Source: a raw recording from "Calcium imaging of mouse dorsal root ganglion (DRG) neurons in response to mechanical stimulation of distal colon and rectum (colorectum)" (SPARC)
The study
The authors keep mouse DRGs connected to the distal colon and rectum (colorectum) ex vivo in warm Krebs solution, apply mechanical and chemical stimuli to the bowel, and image sensory neurons to find which respond and where they lie.

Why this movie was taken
One of many recordings made to survey colorectal afferents across ganglia. This is the T13 ganglion of mouse 20201009 (saline group); the file name indicates graded distension (steps from 15 to 60 mmHg). VGLUT2 neurons express the calcium indicator GCaMP6f (brighter when calcium rises); widefield. Left: fluorescence as deposited, reduced in size. Right: the same field, aligned, showing each spot's rise over its baseline relative to its surroundings (black none, white 7%), lightly smoothed in space and time; changes shared by the whole field are hidden, and focus shifts, movement or debris can light it up. Rings or crescents when tissue shifts are probably dust. 175 frames, one in 7 of 1225, so brief events can be missed. Stimulus onsets, frame times and scale are not recorded; complete recordings in this series last about 30 to 35 s. Only a small share of the neurons serve the colon. Nobody chose this recording for what it shows; it may be uneventful.

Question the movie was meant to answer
Do any neurons in this ganglion change their calcium signal during colorectal distension, and if so, which, when and how?

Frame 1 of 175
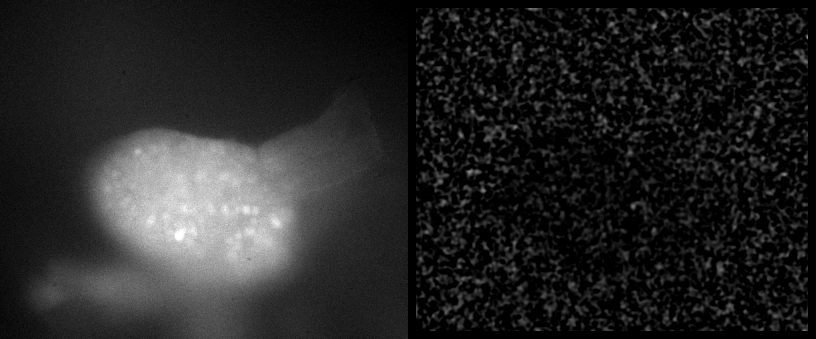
This dorsal root ganglion holds the cell bodies of sensory neurons whose peripheral axons run to the body and whose central axons enter the spinal cord. A fan of tissue leaving one end is probably a root or the spinal nerve carrying those axons. A small minority of neurons at T13 would be expected to supply the colorectum. When distension stretches the bowel wall, mechanically gated channels in their endings depolarise the terminals, and action potentials travel toward the cord and can invade the soma. There, voltage-gated calcium channels open and GCaMP6f brightens; its signal therefore reports spiking indirectly, rising quickly and decaying more slowly. Stepped pressure can in principle separate low-threshold from high-threshold afferents.

At this moment the ganglion looks quiet. Many somata stand out as round spots over a diffuse glow from out-of-focus cells and fibres, and a few in the half away from the sharply focused edge are much brighter. That brightness is resting fluorescence, which could mean strong indicator expression, high resting calcium or an injured cell, so it does not mark them as colonic afferents. The rise-over-baseline map shows only fine speckle, weaker over the ganglion than over the empty bath because more light makes relative noise smaller, so no neuron is detectably responding yet.

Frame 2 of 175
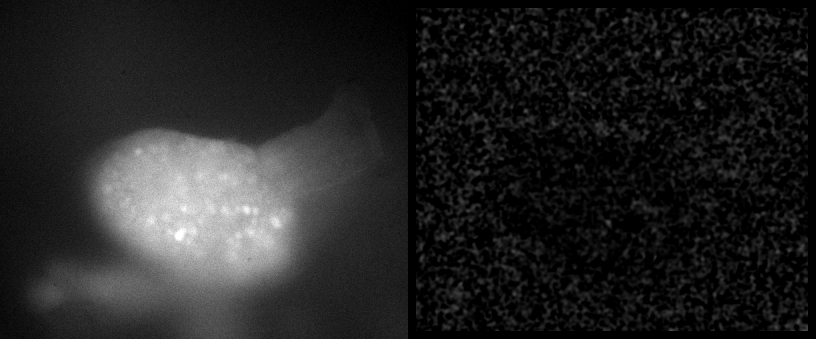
The ganglion's neurons stayed at rest over this interval, with no soma brightening above baseline. The bright somata keep the same pattern, and the rise-over-baseline map holds only speckle that mostly rearranges from one frame to the next. A soma filling with calcium would instead show as a compact, cell-sized spot lasting several frames, because in DRG somata of a closely related mouse preparation GCaMP6f took 1 to 2 s to return to baseline (PMC6513768), and firing prolongs it.

The interval is probably only about 0.2 s, so this silence says little about distension sensitivity. The bowel may not yet be stretched, or its afferents may be below threshold. In that preparation even single spikes raised fluorescence by more than 3%, but out-of-focus glow could dilute such a signal here, so a few spikes might still go undetected.

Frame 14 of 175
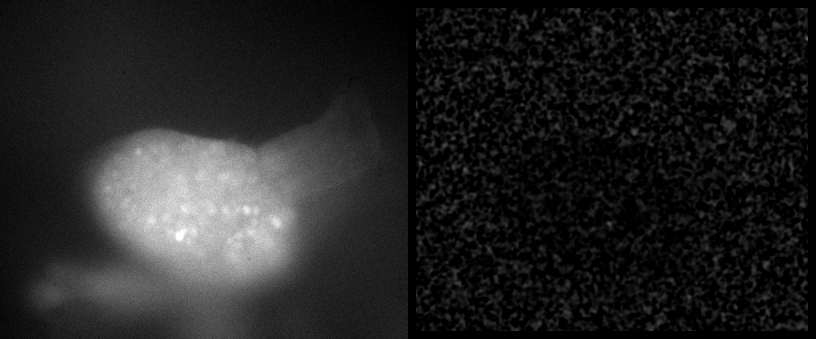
The ganglion's neurons still show no convincing calcium response, although the bowel's first distension step may have begun. Over these 12 frames, probably about 2 s, no soma brightens and holds its rise over baseline. About 1.5 s into the recording, however, the whole ganglion shifts by a few per cent of a soma's width and stays displaced, as it might if the filling bowel tugged on its nerve. If so, any colonic afferents in focus are below threshold at this first pressure, or firing too weakly to detect. A single shift is not proof of stretch, since any disturbance of the chamber could move the tissue.

A couple of faint points recur among the bright somata, one of them present both at the start and now. They are smaller than a soma and stay near the noise level, so slight tissue movement beside a bright cell or fixed debris is likelier than spiking. A soma that fills out and then decays there would change that reading.

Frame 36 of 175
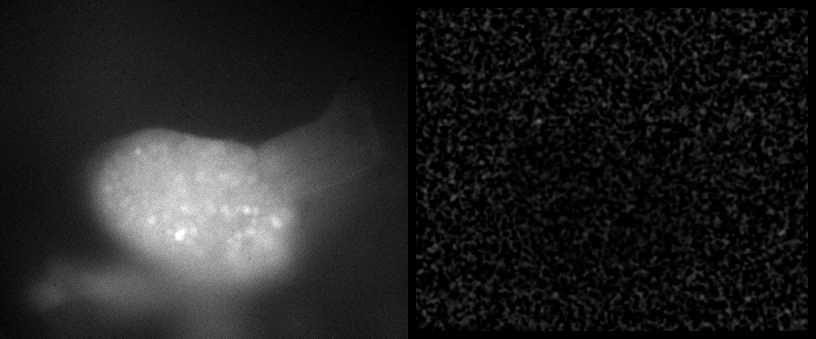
The ganglion's neurons remained without a sustained calcium response over this interval, probably about 4 s, while the tissue completed what looks like one stretch and release. The ganglion holds its displaced position until late in the interval, then springs back over a frame or two, having stayed displaced for roughly 4 to 5 s. That would fit one held pressure step, probably the lowest, being released. No soma fills out and holds a rise, and the bright somata keep their resting pattern. Low-threshold afferents firing strongly in focused somata are therefore unlikely here, though sparse spikes or activity in deep, blurred cells could escape detection.

The faint point among the bright somata strengthens to just under 2% for about a second, then sinks toward the noise, and a second faint patch near it rises by about 1.5% for under a second. The point never fills a soma, so slight movement or debris remains likelier than spiking, although a weak transient in a small or partly focused cell is possible. A new speck at the ganglion's sharp edge appears only at the end, so it is not evidence of a response.

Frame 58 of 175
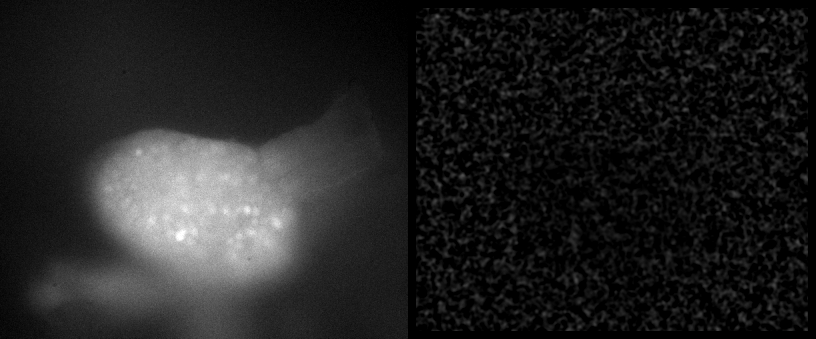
The ganglion's neurons stayed almost quiet through this interval, again probably about 4 s, although a second, somewhat larger stretch has probably begun. After about 1.5 s of rest the whole ganglion is displaced again, farther than before, and is still held there. A repeat with a bigger excursion fits a second pressure step pulling through the nerve better than a random disturbance would.

No soma brightens strongly and holds its rise. About a second into this displacement, a soma-sized patch in a dim cell just beside the row of bright somata rises by about 1% for roughly half a second. A similar weak patch appears beside the brightest soma near the end. Both barely exceed the noise, so they could be a few spikes, noise or a slight focus change. The other speckle is strongest over the bath and the axon-carrying tissue, where there is little light, so it does not point to active fibres. The speck at the ganglion's edge goes and does not return.

If the second step is on, the focused colonic afferents are still below threshold or firing too sparsely to load the soma with much calcium. A slow rise shared by the whole ganglion would be hidden in the map.

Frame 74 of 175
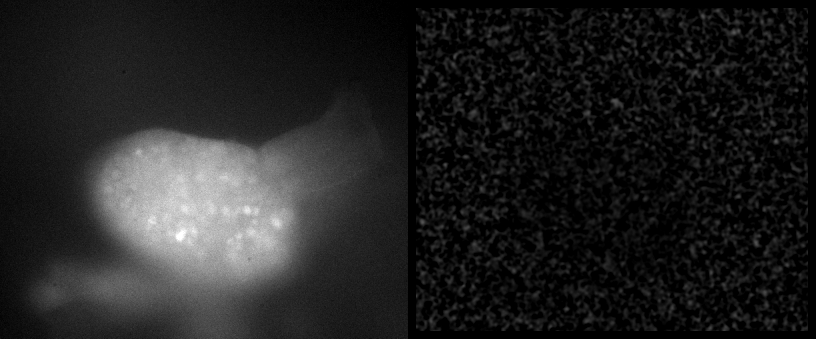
The ganglion's neurons again showed no clear response over this interval, probably about 3 s, as the second apparent stretch ended and a third began. The ganglion springs back about 1.5 s into the interval, having been displaced for nearly 5 s. It then rests for about another 1.5 s and, just before the end, is pulled farther than in either earlier episode. Equal holds, equal pauses and growing excursions look like a graded distension protocol, and a related preparation used 5 s steps of 15, 30, 45 and 60 mmHg (PMC6513768). The movement is thus a likely stand-in for the missing pressure record, though it is not a pressure measurement.

No soma brightens and holds a rise. The slightly stronger specks that appear late lie in the bath just beyond the ganglion's edge and do not persist, so they are noise. Finding no strong response through two probable steps is plausible: in mice, splanchnic afferents to the colorectum are spread over several thoracolumbar ganglia (PMC6288476), so T13 may have few in focus, and those present may have higher thresholds. A neuron firing steadily throughout would be absorbed into its own baseline, so this silence argues against new responses, not against ongoing activity.

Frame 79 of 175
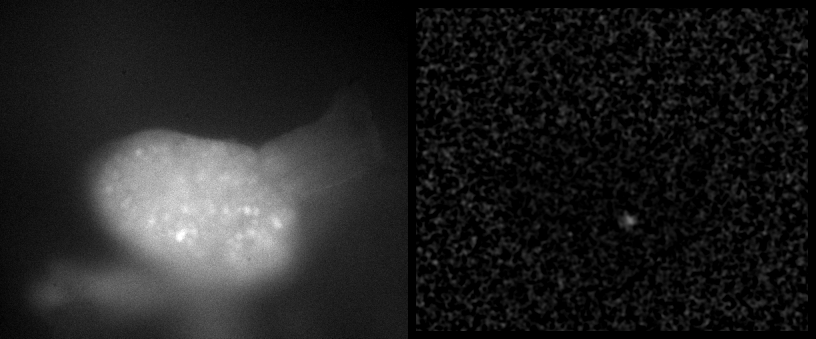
One neuron has probably begun to fire, giving the first convincing calcium rise of the recording within a few tenths of a second of the third and largest displacement so far. A compact, soma-sized spot emerges in a dim cell beside the row of bright somata, away from the brightest one. At rest this cell is no brighter than the tissue around it. Its signal is barely above the speckle one frame after the last quiet view, clear by the next, then stays in place and is strongest now, at about 2.5 to 3%. The rise spans probably about 0.8 s, longer than a single spike's fast upstroke, so a train of spikes is likely, although temporal smoothing blurs the onset.

Movement alone does not explain it: a shift this small should change a cell in such an even patch by well under 1%, and bright neighbours with sharper edges stay dark. The timing fits a colonic afferent crossing its pressure threshold, probably at the third step. In mice, splanchnic serosal and mesenteric afferents typically need more than about 40 mmHg (PMC6288476). Spontaneous firing that happens to coincide remains possible.

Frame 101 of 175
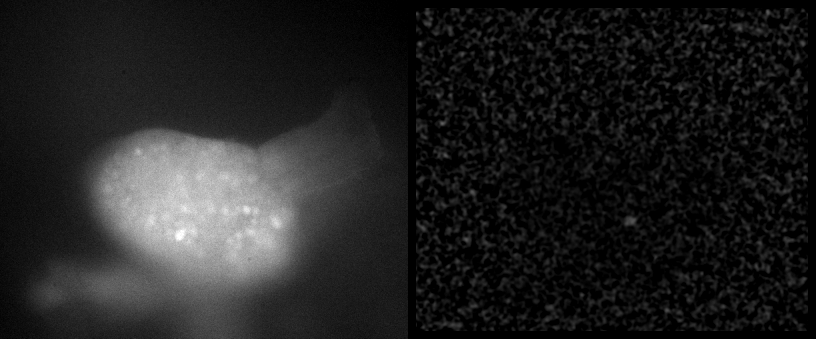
The same neuron fired in at least two bouts while the ganglion stayed displaced, with its calcium dropping nearly to baseline between them. The first rise peaks just after the interval starts, falls unevenly to under 1% by about 2 s, then returns at the same place within the next half second or so. It reaches about 3.3%, dips and rises once more, and is fading now. The ganglion springs back about 3.5 s into the interval, and the last decline follows that release, as expected if the probable third pressure step has ended.

The dip between bouts comes while the displacement is steady, so neither a pressure step nor tissue movement accounts for it. Intermittent firing, adaptation followed by a renewed burst, or a contraction of the bowel wall under held pressure could each cause it. The decline takes 1 to 2 s, about as long as GCaMP6f takes to clear in DRG somata (PMC6513768), so firing may simply have paused. No other neuron has joined in strongly, so the clear response remains confined to one visible cell.

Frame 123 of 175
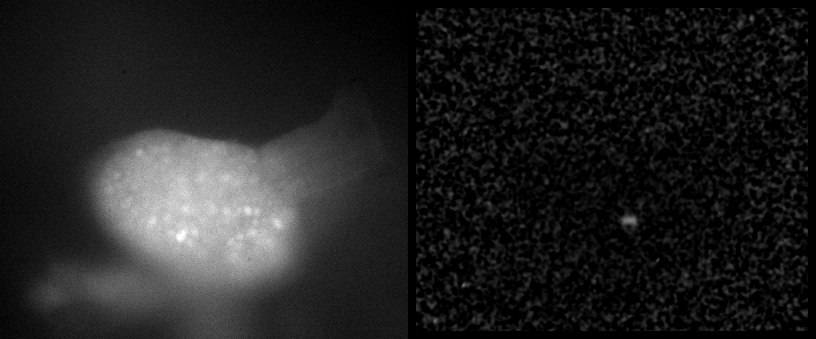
The same neuron has entered a third and stronger bout, which starts with the largest displacement of the ganglion so far. While the ganglion is relaxed the signal sinks almost to baseline, about 1 s into the interval. The ganglion is then pulled farther than in any earlier episode, and within a few tenths of a second the cell brightens, peaking at about 4.4% roughly a second later. It sags, recovers slightly, and still stands near 3% after almost 3 s, so repeated spiking has probably kept reloading the soma. The sequence fits a colonic afferent coding pressure, silent between steps and driven harder by the highest one, probably 60 mmHg. The sag under steady displacement is what partial adaptation would look like.

During the relaxed spell two faint patches appear. The one beside this cell brightens and dims with the ganglion's position, so movement past a bright neighbour explains most of it. The other, next to the brightest soma, reaches about 1.2% for under a second and could be weak firing or a focus change. The active spot keeps its position and its slightly oval shape throughout, as one soma filling with calcium should.

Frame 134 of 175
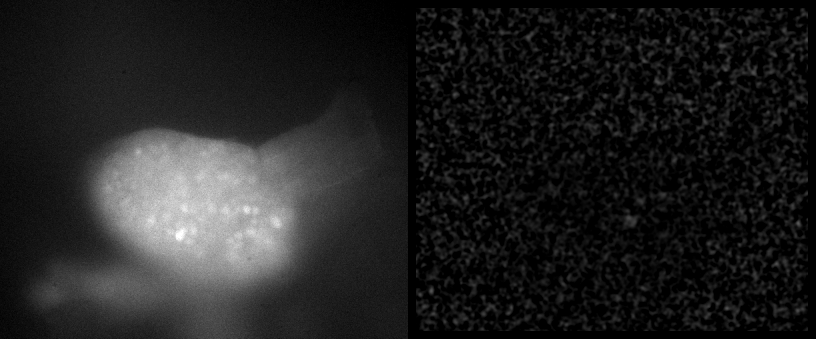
The active neuron's third bout is ending, and its calcium falls faster once the ganglion springs back from its largest displacement. The signal sags slowly for roughly the first 1.5 s while the tissue is still held. It then drops more steeply after the release, to about a third of the bout's peak by now, and still stands above the speckle. The rise has lasted about 5 s, the longest yet, and matches the length of the displacement. Spiking probably continued through the hold and thinned or stopped on release, letting pumps and exchangers clear the calcium.

A colonic afferent that adapts partly to a held pressure and falls silent when the bowel empties would behave this way. A spontaneous burst would have to start and stop with the tissue movement by chance. The spot keeps a steady position and width during the hold, so there is no sign that an adjoining cell was recruited. No other neuron shows a lasting rise.

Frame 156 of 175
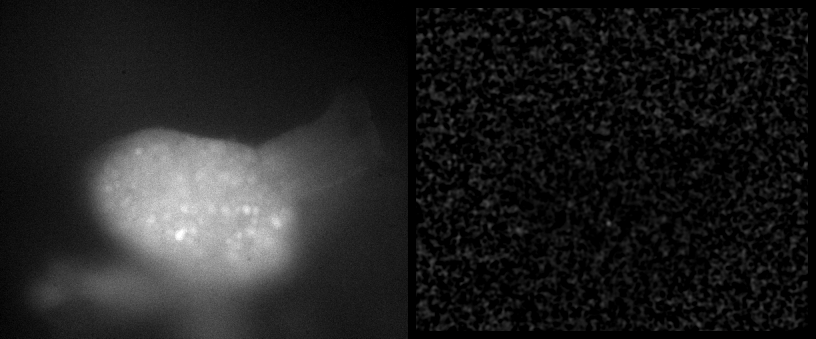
The active neuron has returned to rest and stayed there for most of this interval, probably about 4 s, while the ganglion has stayed near its relaxed position without another pull. The remaining calcium signal is a trace after roughly 0.7 s and lost in the speckle by about 1.4 s, so its soma has cleared the load some 2 s after the release. No strong new bout has followed. This quiet spell is longer than the gaps between its bouts, and it fits an afferent whose stimulus has ended; a few spikes could still pass unseen.

A small point beside that neuron's position, among the bright somata, has been visible for about a second and is near 1.5% at its strongest. It sits where a similar point came and went early in the recording, and it is smaller than a soma. That recurrence, with the ganglion relaxed, favours a small fixed feature or slight movement over a second active cell. No other neuron shows a lasting rise, so the clear activity remains confined to one cell.

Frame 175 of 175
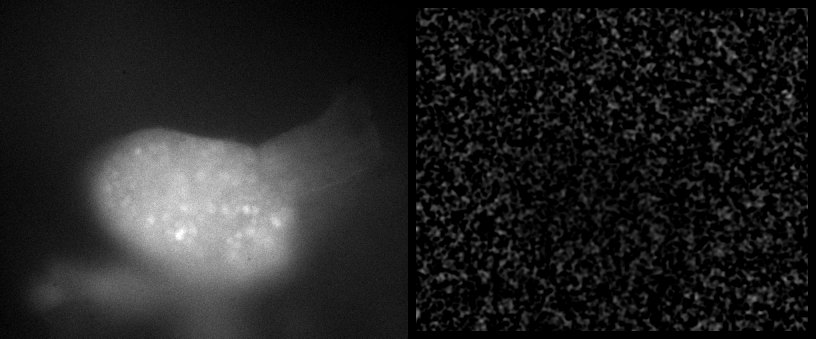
The active neuron stayed at rest through the last 3 to 4 s, and no other soma showed a lasting calcium rise. The small point beside it fades within about 0.6 to 0.8 s and does not return, so it gives no support for a second active cell. The stronger speckle at the very end covers the bath as well as the ganglion, probably because smoothing has fewer frames to average there, so it does not report firing.

Across the recording, one neuron probably fired in three bouts over roughly 12 s. The first two fell within the third of four displacements of the ganglion and its immediate aftermath, and the third, the strongest and longest, began with the fourth and faded after it ended. The first two displacements brought at most a trace. If the displacements mark pressure steps of rising height, this is the pattern of a high-threshold colonic afferent. The pressure trace would be needed to confirm it, and mechanical pull on the nerve or ganglion itself could also have excited the cell. Other afferents could still have responded too weakly, too deep in the tissue or too briefly to be detected.

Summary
This ganglion holds the cell bodies of sensory neurons, a few of which may supply the colorectum. Bowel stretch opens mechanically gated channels in afferent endings; spikes travelling toward the cord can also invade the soma, where calcium entry brightens GCaMP6f. Times assume the usual 30 to 35 s recording.

The whole ganglion was displaced four times, each for roughly 4 to 5 s with pauses of about 1.5 s, and farther each time. This probably reports the four distension steps tugging on the nerve. During the first, no neuron responded convincingly; during the second, one dim cell beside the row of bright somata may have risen by about 1%. That cell rose clearly, by about 3%, within a few tenths of a second of the third displacement (at about 13 to 15 s). Its calcium dropped nearly to baseline, rose again, and fell after release. The fourth displacement brought the strongest rise, about 4.4%, which sagged over the hold and cleared within about 2 s of release. The neuron then stayed at rest to the end.

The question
Probably yes, for one neuron. It is absent from the map in frames 1 and 36, clear at frame 79, strong at frame 111, about a third of that by frame 134 and absent at frame 175. Averaged over the four displacements its rise is 0, 0.7, 3.0 and 4.4% of the surrounding fluorescence. A shift of this size should alter the cell by only about 0.5%, so movement does not make the signal.

If the displacements are the 15, 30, 45 and 60 mmHg steps used in a related preparation (PMC6513768), this is a high-threshold afferent, firing clearly at the third and fourth. The pressure was not recorded with the movie, so the threshold is inferred, and the movie cannot show that the cell is colonic. In another recording of this ganglion (Lyr1) the tissue moves at the same frames, but this cell's rise is barely above noise, perhaps because it is out of focus. Weak, deep, very brief or ganglion-wide responses could have been missed.

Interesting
The neuron's bouts begin and end with the largest displacements. In mice, splanchnic serosal and mesenteric afferents are typically high-threshold (PMC6288476), which would fit. I am fairly confident of the timing, and moderately of distension as the cause. A pull on the nerve or ganglion could excite the cell directly. Pinning the nerve, recording pressure with all 1225 frames and repeating the steps would separate these.

Within the third step the signal collapsed and returned although the displacement was steady. Intermittent firing, adaptation or a wall contraction could explain it, and I cannot choose. Repeating the step with contractions blocked by nifedipine at the bowel would test contraction, unless the bath already contained it, as in the related preparation.

The active neuron had no clearly responding neighbours. In other work, colonic inflammation increases gap-junction coupling among the satellite glia around DRG neurons (PMC4602093); here strong spread seems unlikely, but weak coupling would be invisible. Stimulating one soma while imaging its neighbours, with and without a gap-junction blocker, would test it. A weak patch beside the brightest soma rose by about 1.2% twice, and a retrograde tracer from the colorectum would show whether either cell is colonic.

